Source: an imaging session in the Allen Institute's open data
# Many interneurons at the surface of visual cortex tire of a repeated film

For 26 minutes a mouse watched film clips that never repeated, and the inhibitory neurons at the top of its primary visual cortex stayed busy. Then one film began to loop. Over the next quarter of an hour, many of those cells quietened. When fresh clips returned, they were back within seconds.

Deeper in the same patch of cortex, most interneurons answered the twentieth showing much as they had the first. A small, scattered set became more active during the loop and dropped when it ended. Once running is allowed for, the average over all the interneurons moved by only about 2% through these changes, apart from a brief rise of about 6% as fresh clips returned. What changed was mainly which inhibitory cells were active.

This is one session in one mouse, with one switch from the repeated film back to fresh ones. The effect is large and survives the controls the recording permits. The cell types and mechanisms offered for it are inferences.

## The circuit and the experiment

Cortical interneurons divide their work by target. Parvalbumin cells inhibit pyramidal neurons near the cell body, somatostatin cells inhibit their dendrites, and VIP cells mainly inhibit other interneurons. Layer 1, roughly the outermost 100 µm, has its own inhibitory population. Its cells sit among the tips of pyramidal dendrites, where input arrives from other cortical areas, higher-order thalamus and the cholinergic system. In auditory cortex about two-thirds of them express the marker NDNF, and these deliver long-lasting inhibition to the dendritic tips (Abs et al., 2018, Neuron). They are well placed to regulate how much context influences a sensory response.

The mouse, a five-month-old male, expressed the calcium indicator jGCaMP8s in inhibitory neurons of all classes. Eight planes, 400 µm across and 46 to 325 µm deep, were imaged together about 9.5 times a second. They held 484 distinct cell bodies with usable signal. I treat the planes at 46 and 83 µm as layer 1, on depth alone. "Activity" means a cell's fluorescence after subtracting the glow of the surrounding fibres, so percentages are changes in brightness and not in spike rate.

This was a passive session at the first stage of a learning study. The mouse was head-fixed on a disc and ran for 77% of the time. It saw 28 different clips, then one 81-second film 20 times without a break, then 27 more clips. I call the clips "fresh" because each appeared only once that day; what they showed, and whether the mouse had seen any of them on earlier days, is unknown. Neural responses showed that the pictures arrived two seconds later than their logged times, and all timings here allow for that.

## Layer 1 cells fade with repetition and rebound with fresh clips

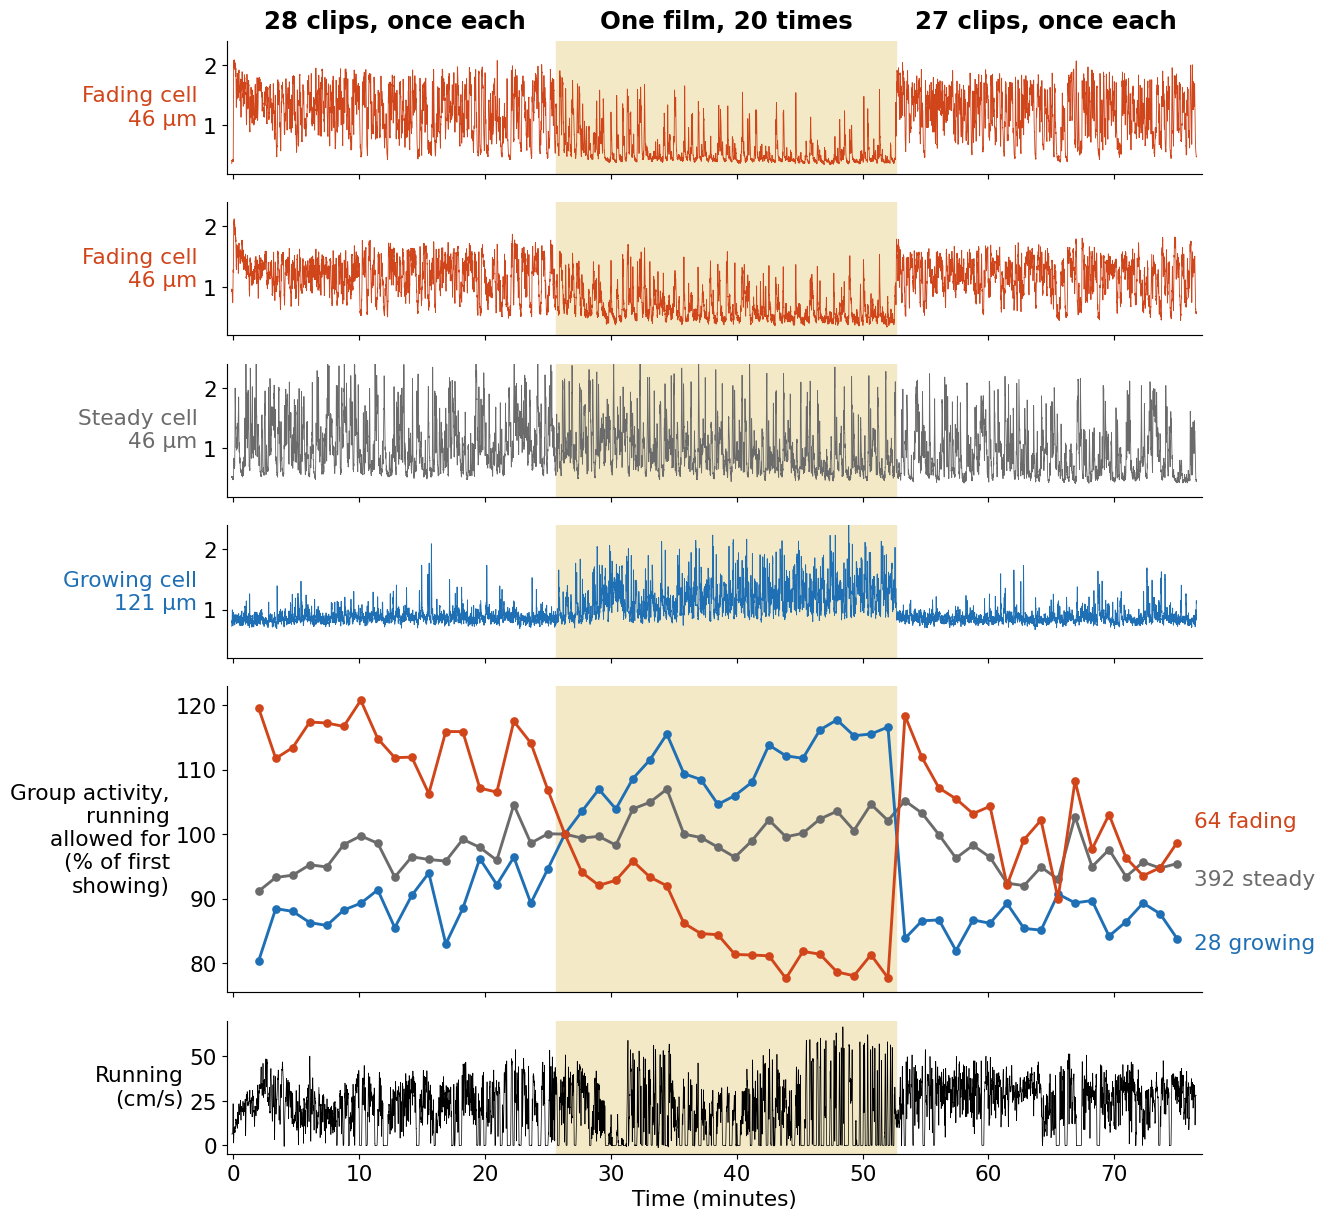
The figure shows four single cells, each scaled to its own session mean, above the group averages and the animal's running. The fading and growing cells shown are among the strongest examples.

I sorted cells by how they changed between the last five showings and the seven minutes of fresh clips that followed, allowing for each cell's dependence on running. Sixty-four cells (13%) rose by more than 20%; these are the fading cells. Twenty-eight (6%) fell by more than 20%; these are the growing cells. The other 392 I call steady. The groups are cuts through a continuum, but the event is real. At points in the session away from this switch, no more than nine cells ever rose that much.

The fading cells earn their name from an earlier period that played no part in choosing them. By showings 11 to 15, 63 of the 64 were less active than on the first showing, by a median of 17%. Steady cells as a whole had not changed, although those in layer 1 had slipped by about 8%. Most of the fading cells' decline took about ten showings, or 14 minutes, and then it levelled off. The cells were already 9% lower on the first showing than during the preceding clips, so this film probably also suited them less well. Film content cannot explain the further decline, because the content stayed the same.

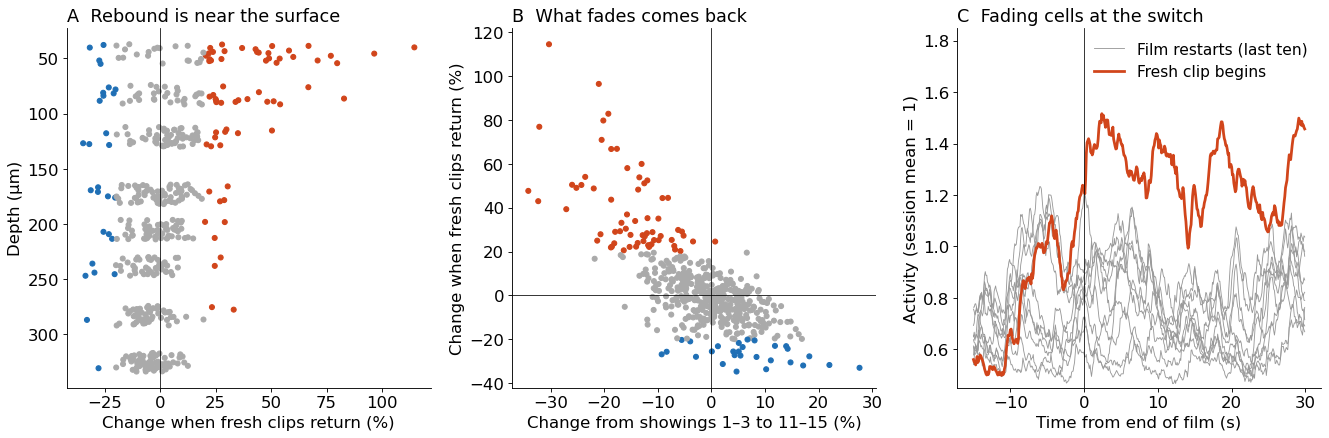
The rebound had a median size of 30%, and the largest was 115%. It restored the cells to 98% of their level just before the loop. It was also concentrated at the surface (panel A, with fading cells in orange and growing cells in blue). Fading cells made up 28 of 52 cells at 46 µm, 16 of 52 at 83 µm and 9 of 68 at 121 µm. Among the 312 cells deeper than that, there were only 11. Within layer 1 they were intermingled with other cells and formed no patches.

Across the population, the more a cell had faded, the more it rebounded (panel B; rank correlation −0.65). Recovery was far quicker than the decline. Within half a second of the first fresh clip, the fading group exceeded any level it had reached in the previous 15 showings (panel C). That is not a clean latency, because a bout of running and the film's closing scene had already lifted the cells. Still, their activity over the next ten seconds averaged 1.36 times their session mean, against 0.58 to 0.96 in the opening ten seconds of the 20 showings. The rebound then partly subsided, but over the final 16 minutes the cells remained 20% above their late-loop level.

Cells that recover this quickly were not exhausted. More probably their input had weakened for this particular film, or something was holding them down while it played. There is a precedent over longer times: NDNF cells in auditory cortex respond less after sounds have been repeated without predicting anything, and more after sounds acquire meaning (Abs et al., 2018). Here a similar decline developed within minutes, in vision, under passive viewing.

## Running drives nearly every cell, but accounts for only part of the fade

Running was a powerful influence on this circuit. It significantly raised activity in 447 cells (92%) and lowered it in 13. The median cell was 38% brighter during sustained running than at rest. Such broad recruitment agrees with earlier work, in which VIP, somatostatin and parvalbumin cells all increased their activity with locomotion during visual stimulation (Pakan et al., 2016, eLife).

This matters because the mouse also changed during the loop. It ran for 80% of the first three showings and 46% of the last five, when it alternated short sprints with rests. In the seven minutes after fresh clips returned it ran for 92% of the time. With no allowance for running, the whole population rose by 13% at the switch and the fading cells by 59%, so behaviour accounts for about half of their raw rebound.

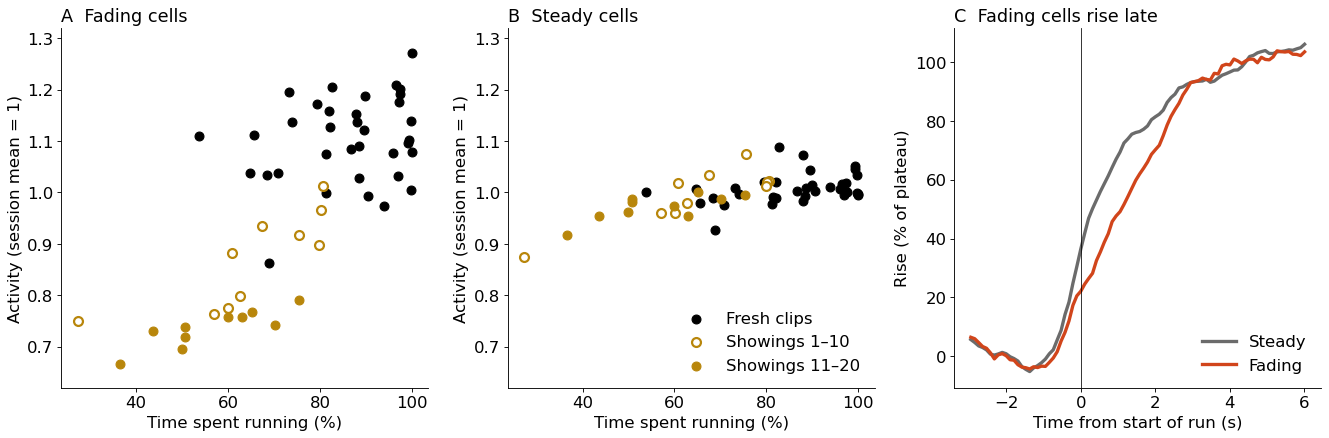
The other half persists when behaviour is matched. Each dot in panels A and B is an 81-second stretch. Among stretches in which the mouse ran for 50 to 80% of the time, fading cells averaged 1.08 times their session mean during fresh clips and 0.75 during showings 11 to 20. Steady cells gave 0.99 and 0.98. Counting only moments of sustained running, the rebound was 35%. It was present at rest too, although the mouse supplied only 17 seconds of rest just after the switch.

A general rise in arousal should have lifted state-sensitive cells at every depth. Yet among the third of cells most sensitive to running, those in layer 1 rose by about 20% at the switch, while those deeper than 150 µm changed by 2% or less. The pupil was not available, however, and a form of arousal that acts selectively on layer 1 remains possible. It could even be the mechanism.

Optical causes fit the rebound poorly. The focal planes ended the session within 3 µm of where they began. The rebound was visible in the cell bodies before any background subtraction, and was only 3% in the fibres around them. About a quarter of the cells in the same two upper planes moved the opposite way. Those planes did dim slowly, and the fading cells were losing about 3% per ten minutes even before the loop, against 11% per ten minutes over the first ten showings. That trend could account for about a third of their 17% decline. It cannot produce their sudden recovery.

## The fading cells were a distinct ensemble before anything repeated

During the opening clips, the future fading cells already rose and fell together. With running discounted, pairs of them correlated at 0.38, twice the 0.19 found among steady cells. This was not simply a matter of sharing a depth. Within layer 1, fading cells correlated at 0.44 with one another and at 0.24 with their steady neighbours. Even among the other 420 cells, a preference for fluctuating with this ensemble predicted how a cell would change at the switch, about half an hour later (rank correlation 0.65).

The ensemble was also slow. Across 78 starts of running throughout the session, both steady and fading cells were already rising 0.3 to 0.4 seconds before the disc moved. Steady cells were halfway to their plateau 0.3 seconds after the start, whereas fading cells took 1.2 seconds (panel C above). The lag was there before the loop began, and within layer 1 alone fading cells trailed their steady neighbours by about 0.8 seconds.

Nor did fading cells mark every change of picture. At the 53 joins between one fresh clip and the next, steady cells gave a brief rise of 2.6%, peaking at 0.3 seconds. Fading cells gave none (−0.7%, with a standard error of 0.8%). Their level depended on minutes of viewing history much more than on the last cut.

Position, slowness and shared fluctuations together suggest a cell type with a common input, most plausibly NDNF neurogliaform cells. That is a guess, and slow calcium handling could account for some of the sluggishness. Other candidates exist. VIP cells are driven by novel images and suppressed by familiar ones (Garrett et al., 2020, eLife). Chandelier cells at the lower border of layer 1 lose visual responses with repeated experience (Seignette et al., 2024, eLife).

## A smaller set moves the opposite way

The 28 growing cells were 7% more active on the first showing than during the preceding clips, and had gained a further 16% by the last five showings. When fresh clips returned they dropped by a median of 26%, and they stayed down for the rest of the session. Away from the start and end of the loop, no more than four cells ever dropped by over 20%. Growing cells occurred at every depth. Before the loop they had been slightly anticorrelated with the fading cells (−0.06), in a population where positive correlation was the rule.

They are probably not a single type. The 14 at 121 µm or shallower were 31% more active during running. The 14 deeper ones had no consistent response to running, with a median of 2%, and were closely tied to the film, which predicted 44% of their moment-to-moment variation.

The deeper ones may be somatostatin cells. In layer 4 of visual cortex, somatostatin cells become more active over days as a grating becomes familiar, while parvalbumin cells become less so (Hayden et al., 2021, Journal of Neuroscience). Somatostatin cells also inhibit NDNF cells (Abs et al., 2018). Their growth could therefore contribute to the fade at the surface.

The evidence for this group is weaker, however. Its activity was already climbing by 4% per ten minutes before the loop, close to the 5% during it. Some growing cells may simply prefer this film, and their drop at the switch is better established than any growth caused by repetition. Their weak anticorrelation with the fading cells is no proof of a synapse, and the deeper cells' lack of a consistent running response is not what Pakan and colleagues found for typical somatostatin cells.

## The film stays legible while the surface response flattens

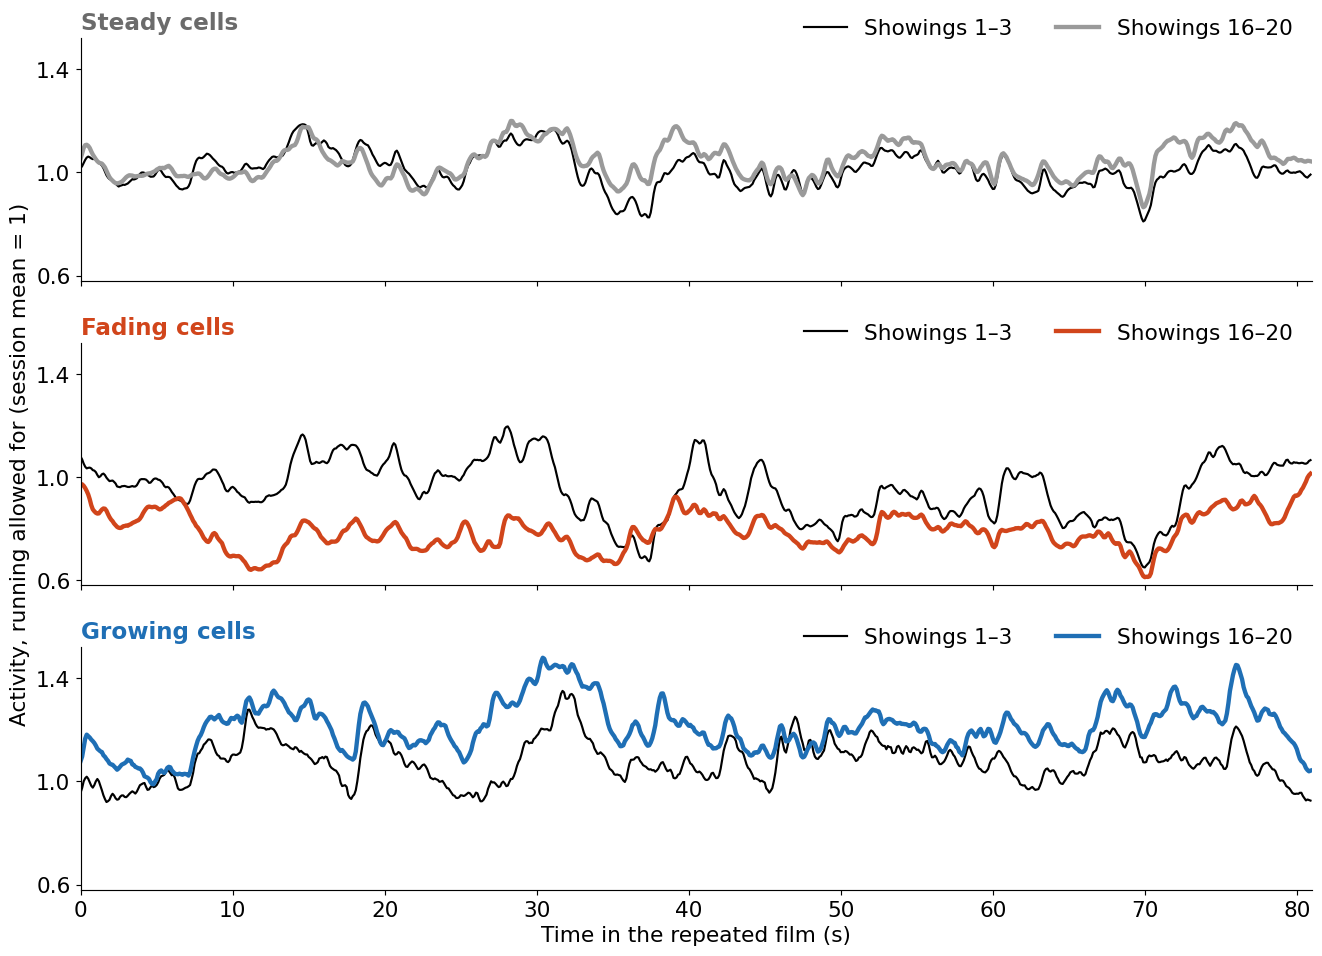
The figure follows each group through the film, early and late in the loop. Every one of the 484 cells followed the film more consistently than chance. With running discounted, a typical cell's response on one showing correlated at 0.64 with its average on the others. On showings left out of the prediction, the film accounted for 24% of the median cell's variation, running for 32%, and the two together for 62%. The film's share was 16 to 22% in the upper four planes and 26 to 33% in the lower four, as might be expected closer to the main thalamic input.

The interneurons together identified which of the film's 81 seconds was on screen 97% of the time, where chance is about 1%. Accuracy was 98% during running and 93% at rest. Patterns from the first five showings still identified 91% of the seconds in the last five, almost the same as the 92% obtained from showings 11 to 15. The mouse had evidently not stopped seeing the film.

Individual preferences were largely stable, with some drift. Response profiles from the first and last five showings correlated at 0.74 in steady cells, 0.80 in growing cells and 0.61 in fading cells. The single best moment was less secure. It stayed within 1.5 seconds in 29% of cells, against 41% when early and late showings were mixed on both sides of the comparison.

From the first five showings to the last five, steady cells kept 95% of their film-locked modulation, and fading cells kept 73%. The loss was uneven. Between 9 and 36 seconds into the film, the fading group lost 26% of its activity, against 12% elsewhere. I picked that stretch by eye, but separate sets of showings agreed on where the loss fell (correlation 0.52).

The flattening of the peaks is about what a general weakening of the cells' activity would give. The extra loss in one stretch hints that excitation also weakened, or inhibition grew, for particular scenes. The steady cells may keep their responses because they pool input from local excitatory neurons that continue to represent the film.

## Without a film, the same cells part company

The recording includes only about seven seconds without a film at each end, too little to describe spontaneous activity patterns. The two glimpses nevertheless agree. At both ends, 401 cells (83%) were more active with a film than without one, and 29 (6%) were less active.

When the very first clip began, fading cells doubled their activity, steady cells rose by 40% and growing cells fell by 8%. When the last clip ended, fading cells fell by 48%, steady cells by 33% and growing cells by only 4%. The mouse also paused at that moment, which may enlarge those falls, and its running went unrecorded for most of both glimpses. Growing cells were a mixture: they supplied 11 of the 29 cells that were more active without a film, while others responded strongly to the first clip. No fading cell was among the 29.

A cell's response to the very first clip predicted its change when fresh clips returned 53 minutes later (rank correlation 0.51). For the fading cells, a much-repeated film acted somewhat like no film at all. They sat near 0.7 times their session mean in both conditions, against 1.1 during fresh clips. One plausible reading is that the same input is engaged when pictures first appear and when they become new again. Growing cells were not simply returning to a resting level. The typical one reached 1.2 times its mean late in the loop, against about 0.8 without a film and 0.9 with fresh clips, so the repeated film seems to have driven it.

## What this suggests about the circuit

The session shows two kinds of signal within one inhibitory population. Most interneurons reported the current scene and whether the animal was running. About four in ten layer 1 cells also faded while one film played over and over, with a decline that took minutes and a release that took seconds.

My guess is that control of pyramidal dendrites changes hands as a scene becomes familiar. Layer 1 cells, driven by long-range input, would dominate while the pictures are new, and locally driven somatostatin cells would take over as they repeat. Abs and colleagues proposed such a trade for auditory cortex. This recording contains no pyramidal cells or molecular labels with which to confirm it. It also cannot separate memory of a particular film from a broader loss of interest, because the repeated film never returned after the fresh clips. Alternating familiar and fresh scenes while tracking the pupil would tell the two apart.

